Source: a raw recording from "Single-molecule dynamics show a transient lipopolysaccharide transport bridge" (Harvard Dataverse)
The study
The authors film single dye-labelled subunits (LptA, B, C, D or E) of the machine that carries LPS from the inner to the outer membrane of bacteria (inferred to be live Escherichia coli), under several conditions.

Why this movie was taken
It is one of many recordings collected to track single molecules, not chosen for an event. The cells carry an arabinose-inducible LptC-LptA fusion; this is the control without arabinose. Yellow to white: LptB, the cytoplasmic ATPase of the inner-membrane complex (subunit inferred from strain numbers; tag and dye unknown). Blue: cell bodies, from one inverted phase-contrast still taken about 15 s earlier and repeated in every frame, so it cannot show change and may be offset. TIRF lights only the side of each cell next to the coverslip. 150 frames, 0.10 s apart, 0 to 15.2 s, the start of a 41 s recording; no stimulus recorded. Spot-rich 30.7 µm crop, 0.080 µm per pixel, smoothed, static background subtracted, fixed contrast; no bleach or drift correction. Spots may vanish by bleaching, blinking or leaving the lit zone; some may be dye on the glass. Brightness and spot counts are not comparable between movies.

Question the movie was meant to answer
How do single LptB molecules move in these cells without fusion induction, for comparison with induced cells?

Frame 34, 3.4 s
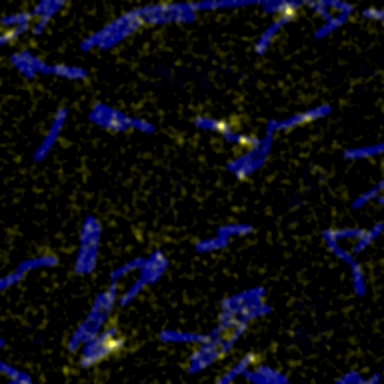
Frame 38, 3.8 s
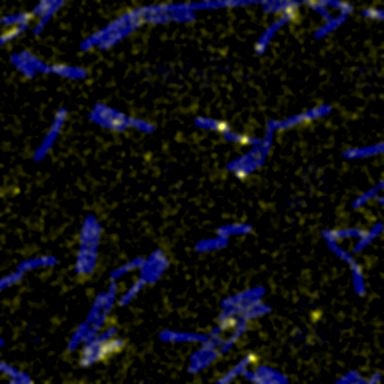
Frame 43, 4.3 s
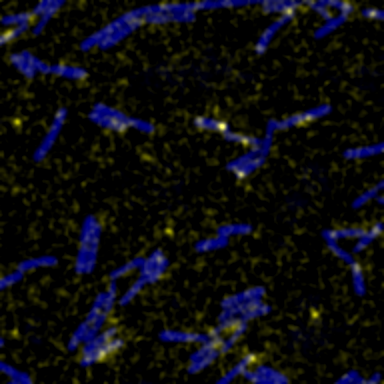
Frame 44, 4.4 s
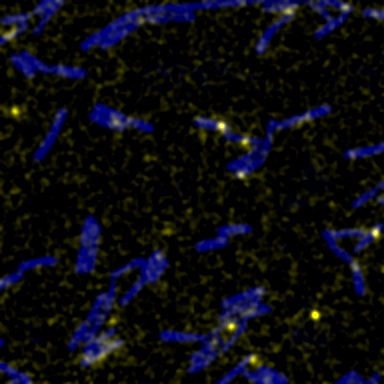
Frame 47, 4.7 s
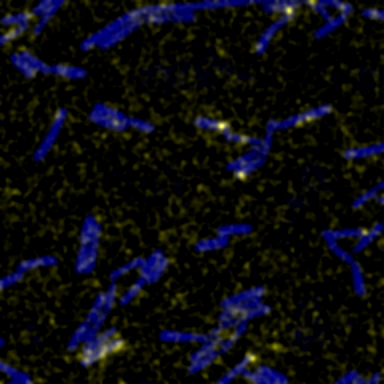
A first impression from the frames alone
One site holds compact LptB twice, about 6 s apart. Frames: the compact LptB held from about 3.3 to 3.6 s and the brighter one held from about 9.5 to 12 s lie at the same place, within about 0.1 µm by eye. A weak concentration is already near that place at 8.7 and 9.1 s. The notes treated these as separate events. Inference: a fixed acceptor, such as a complex linked to an outer-membrane LptDE, may lose and regain LptB from this cell's mobile pool. Exchange of the cytoplasmic ATPase at a lasting bridge would be informative. A dye recovering from a long dark state, or a sticky spot on the glass, fits equally well from these frames.

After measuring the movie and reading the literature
Labelled LptB reappears near one cell end
In one bacterium a spot of a lipopolysaccharide-transport protein and, about 6 seconds later, a spot at least twice as bright appeared at the same place near one end, but the brighter one then slid away, and one such case cannot tell a reused docking site from crowding or chance.

The tests that would decide this could not be run: a second colour for LptD, unsaturated raw counts, and the remaining 26 s. The comparison with off-cell sites was run but is not decisive. What follows concerns one site in one cell.

LptB is the ATPase that powers LPS extraction. A place that loses and regains it would suggest a lasting bridge whose motor is exchanged. The coincidence of place is real. A spot at 3.2-3.6 s and a brighter one from 9.5 s lie 0.11 µm apart, within the scatter of spots injected into the same haze. Between them the site is as dim as the haze. Frame 25 adds a one-frame visit.

The two episodes differ. The first has about ordinary single-spot brightness. The second is at least twice as bright and exceeds all 864 strong detections outside this cell, though its value is extrapolated above saturation. It stays until about 14.1 s, and from frame 122 slides up to about 0.7 µm along the cell. This argues against dye on the glass and against the same single dye waking up. More than one dye is my inference from brightness. I first thought two spots could be seen meeting and parting. A proper null removed that: only 1 of 14 frames (140) beats single spots in haze.

Chance gives a mixed answer. Of 15 compact events in this cell before the second hold, 2 fell within 2 px of the site. At least one is expected with probability 0.26, at least two with 0.036 (0.01 at a stricter threshold, 0.14 or 0.045 within 3 px). That counts against chance, but the cell was picked by eye and the two visits, 0.8 s apart, may be one molecule. Returns after a dark gap occur in all five other movies, 1-6 pairs from 96-149 holds each, induced and uninduced, more often than at neighbouring distances. Blinking dyes would do the same. Off cells, 9 of 35 events return, from three sites.

Processing matters. TIRF projects the curved tip into a small area, which can pile up positions. Smoothing and two-fold enlargement merge neighbours within about 0.25 µm, saturation hides brightness, and the spot-rich crop favours crowded cells. These could produce the coincidence of place, though not the dark gap or the slide.

The nearest work I opened, PMC7536177, shows that labels re-emit at one place over seconds. What is new is one anecdote for LptB. The source paper could not be opened.

I conclude: position reuse seen, cause untested; separate visits by mobile LptB are likeliest, and a lasting acceptor stays possible at 8-10%.

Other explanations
1. Fixed acceptor, such as an LptDE-linked bridge, that loses and regains LptB, about 10%. For: position, dark gap, two earlier visits (P 0.01-0.14), pair excess in other movies. Against: the second object leaves while lit; no LptD channel.
2. One dye recovering from a dark state, about 10%. For: common (PMC7536177), recurs off cells. Against: second episode at least twice as bright, which needs other dyes or a change in dye or height.
3. Dye on the glass, about 5%. For: off-cell returns in 9 of 35 events, from three sites. Against: it slides along the cell.
4. One bright aggregate or over-labelled particle that wandered in, about 10%. For: brightness, joint motion; 13 of 14 frames do not beat a single-spot null. Against: frame 140, which may be motion blur.

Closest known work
PMC7536177 (opened at search terms), nearest: single dyes and fluorescent proteins re-emit over seconds and mimic clusters. Same: repeated detection at one spot. Differs: PALM labels, other proteins, no brightness doubling. Left as new: one anecdote for LptB.
PMC11898776 (opened at search terms): cites the source for bridge formation in E. coli; LptD remains at poles that lack LPS transport; bridge formation seems spatially controlled. Differs: no LptB tracking; gives no support for an active bridge at a tip.
PMC5147803 (opened at search terms): confined motion of TonB and FepA in E. coli. Differs: other proteins, no site reuse.
PMC4643199 (opened at search terms): transient co-localisation must be told from chance overlap. Differs: GPCRs.
PMC10842706 (source): could not be opened.

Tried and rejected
RETRACTED from my first draft: that two emitters are resolved before and after the second hold. The two-Gaussian fits of a check had no null; with one only frame 140 stands out, and one frame may be motion blur. Also retracted: ten events by estimate, now counted.
Free width in episode 2 is 3.36 px, against 3.10 simulated for one emitter and 3.35 for two 3 px apart; saturation and motion widen it too, so it is not decisive.
All-pair hold analysis without a dark-gap rule is dominated by fragmented dim tracks. In-cell recurrence 113 of 243 against off-cell 9 of 35 looks higher in cells, which goes against my reading, but long-lived emitters inflate it; the first reader's refutation test is therefore unsettled. The off-cell area ratio there divides by zero and is ignored. Aperture flux is clipped.
Not possible: the remaining 26 s, unsaturated raw counts, an LptD channel.

